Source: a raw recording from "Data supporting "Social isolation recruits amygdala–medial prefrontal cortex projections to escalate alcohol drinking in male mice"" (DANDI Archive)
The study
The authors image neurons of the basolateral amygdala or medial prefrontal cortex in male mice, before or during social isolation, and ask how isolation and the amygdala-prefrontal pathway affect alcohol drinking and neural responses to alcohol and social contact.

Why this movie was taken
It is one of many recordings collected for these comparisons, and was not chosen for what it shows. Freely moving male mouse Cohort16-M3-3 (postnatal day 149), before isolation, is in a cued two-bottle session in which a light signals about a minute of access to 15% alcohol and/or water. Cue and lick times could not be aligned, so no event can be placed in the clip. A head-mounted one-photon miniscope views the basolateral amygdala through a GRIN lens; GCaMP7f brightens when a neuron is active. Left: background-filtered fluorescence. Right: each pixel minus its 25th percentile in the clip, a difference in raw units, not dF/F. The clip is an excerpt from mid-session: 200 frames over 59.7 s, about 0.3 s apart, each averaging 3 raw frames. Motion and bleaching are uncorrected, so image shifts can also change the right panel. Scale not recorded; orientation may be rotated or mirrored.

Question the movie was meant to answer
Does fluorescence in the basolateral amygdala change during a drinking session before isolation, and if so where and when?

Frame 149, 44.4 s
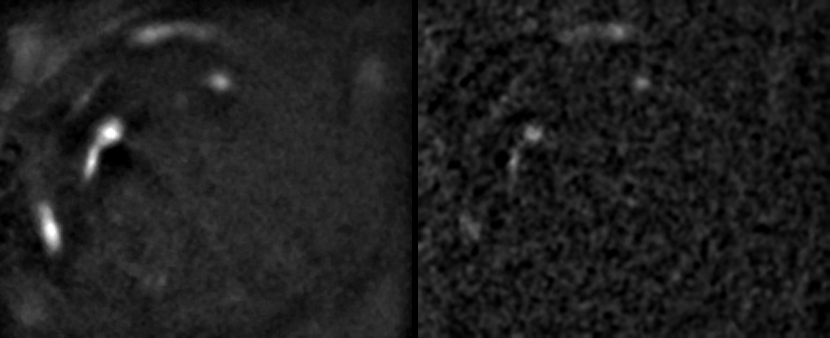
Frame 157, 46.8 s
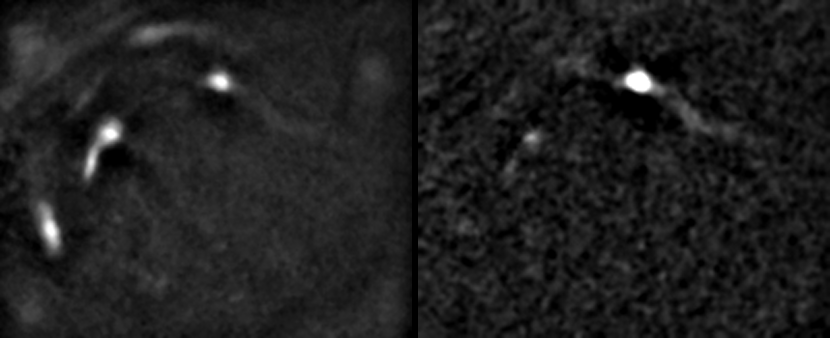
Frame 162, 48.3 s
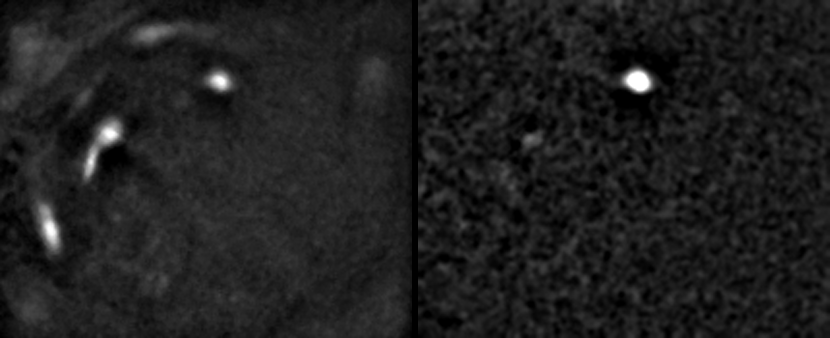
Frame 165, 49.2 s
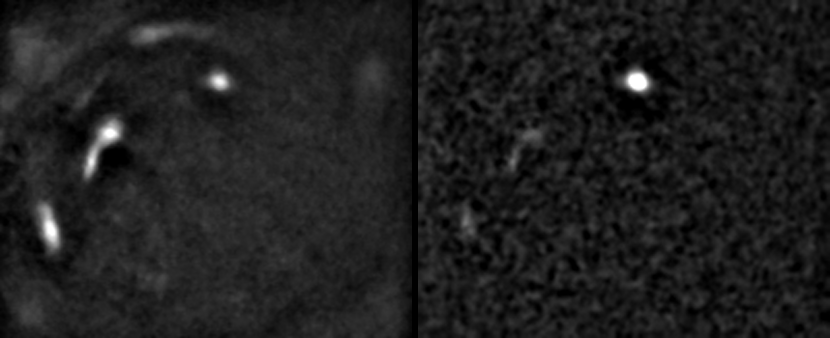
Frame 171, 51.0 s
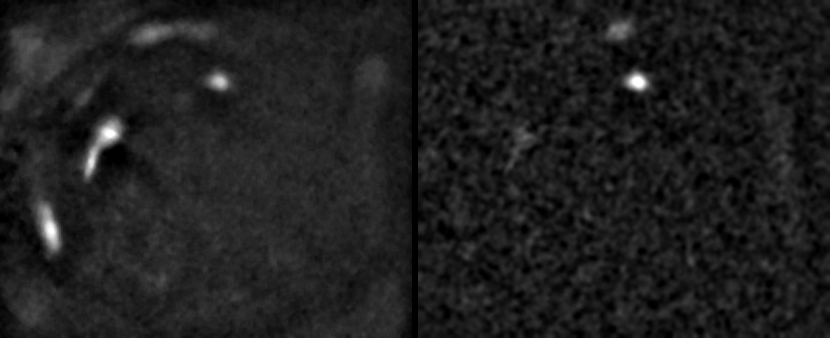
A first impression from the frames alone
Both large bursts follow a weak elevated prelude of nearly equal length in the same cell. The compact cell holds a small, compact gain from about 42.9 s before its abrupt jump at 46.8 s. The far-end neuron holds a modest gain from about 49.8 s before its jump at 53.7 s. Each prelude lasts about 3.9 s, then signal rises steeply within about 0.3-0.6 s. This could be low-rate firing or subthreshold calcium that builds before a burst, as with slowly accumulating excitation or gradual release from inhibition. With only two cases, the match may be chance. The compact cell's prelude also overlaps a shared gain in other sources that fits a focus change, so it is the less secure of the two.

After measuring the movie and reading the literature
Weak glow before two amygdala bursts, not general
Two amygdala cells were slightly brighter for several seconds before each flared, but the lead times differ, two other large rises in the same clip had no such lead-in, and cells in other mice showed no clear excess of it over chance.

The test that would decide this, many bursts from the same cells over the full session at the raw rate, could not be run. No spikes, voltage or timed licks exist here, so cause and mechanism are untested.

What is seen: in this one-minute clip a compact amygdala cell flares at 46.8 s and the far end of an upper source at 53.7 s. In 2 of these 2 bursts the cell is already about 8-10% of its maximum above its earlier level. But the leads differ, 6.0-8.4 s against 3.6-5.7 s, so the reported equal 3.9 s does not hold. And only 2 of 4 testable large rises in the clip have such a foot: the far cell's rises from 18.6 and 30.3 s do not.

For the far cell the prelude is ordinary. Elevations at least as large are found at 18-41% of other window positions, depending on correction and on whether larger events are avoided, and a bump three quarters as large at 43-46 s is followed by no burst for about 7 s.

For the compact cell the picture is less comfortable for my reading. Its prelude exceeds every other window before the burst, although those 111 windows overlap and there is one burst. Part is shared: the trace follows the kinked source (r=0.73) and static-source gain (r=0.63), and correction halves the prelude (3.86 to 2.08). Terms trained before 39 s, however, leave most of it. Focus, common activity and the cell's own firing all remain open.

In four amygdala movies from other mice, 15 of 54 steep transients had a raised foot against 11.0 expected from the same cells (p=0.11); by first event per cell, 10 of 36 against 7.7. Prefrontal cortex gave 2 of 12 against 2.5. One of six threshold settings did give ranks above chance (0.67, CI 0.58-0.75), which speaks for a small effect. Adding an artificial 8% foot to every event lifts the count to 31 of 54, so a universal prelude would have been found.

Averaging three frames and subtracting a percentile cannot make a multi-second rise. Out-of-focus light in a one-photon image could contribute, and a short excerpt can make two cases look like a rule.

I conclude that irregular low-level activity preceded two large transients, with shared gain in one (about 65%). The supralinear indicator may sharpen the step; this is inference. The nearest paper opened shows that weak calcium signals can be subthreshold, in culture and over fractions of a second. The source passages read do not address preludes. What remains is two cases, not a rule.

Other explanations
1. Mostly shared gain, focus or position: compact cell about 35%, far cell about 5%. For: r=0.63-0.73 with kinked source and gain; nuisance terms halve the compact prelude (3.86 to 2.08). Against: terms trained before 39 s leave 3.79 units, and the halved prelude is still that cell's largest; gain could also be co-active neurons. Far prelude hardly changes (3.40 to 3.31).
2. True build-up or release from inhibition before bursts: about 8%. For: the compact case; isolated cases elsewhere; the rank result above. Against: no excess in counts; far rises from 18.6 and 30.3 s have no raised foot; similar bumps without bursts. Spikes and subthreshold calcium cannot be separated at 0.3 s.
3. Light spread between neighbours: under 10%. The near end has a bump at about 45 s, but joint three-footprint fits keep the far prelude, and it rises while the compact signal decays.
4. Noise, splice or saturation: not supported. Frame differences are even and elevations are 2.4-6.3 SD depending on fit.
5. Processing. Averaging 3 raw frames blurs onsets by about 0.3 s and the 25th-percentile subtraction is a constant per pixel; neither can make a multi-second rise. One-photon projection can mix out-of-focus light into a cell, and the band-pass filter makes dark surrounds, so a partly out-of-focus origin is not excluded. The 60 s excerpt could make two lead-ins look like a rule.

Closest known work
Nearest: PMC11452489 (opened, passages): in cultured neurons calcium signals come from subthreshold plateaus as well as spikes, and single spikes are weak. Same ambiguity about weak signals; its plateaus last about 200-500 ms, in culture, with no multi-second prelude. What is left as new here is only two in vivo BLA cases, not a rule.
PMC10060165 (opened, passages): jGCaMP7f Hill coefficient 3.1, less linear than jGCaMP8; may explain the foot and leap, does not study preludes.
PMC12044035 (opened, passages): nonlinear calcium-to-spike relation, single spikes often invisible; spinal cord and cortex.
PMC13735391 (opened, passages): sparse BLA GCaMP7f calcium events under urethane, late in UP states, depolarizations in consecutive UP states; no burst preludes in the passages read.
PMC8260785 (not opened, abstract): zebrafish hindbrain activity rising seconds before saccades; behaviour-linked, unlike this.
PMC13633117 (source, passages): same recordings, different question.

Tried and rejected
Two scripts failed on errors and were fixed. Joint nuisance fits are noisy and the gain term absorbs some cell signal, so both versions are reported. I withdrew a comparison that set the 44.4 s bump's peak against the prelude's mean; like for like the bump is about three quarters as large. Raw 10 Hz frames and the full session were not available, so spike-level deconvolution and a session-wide test within each cell could not be run. Automatic ROIs in other movies may include overlapping cells or edges. The near-end rise at about 3.6 s and any event before about 9 s have too little baseline to test. "Not real" refers to the matched, general prelude, not to the pixel elevations.

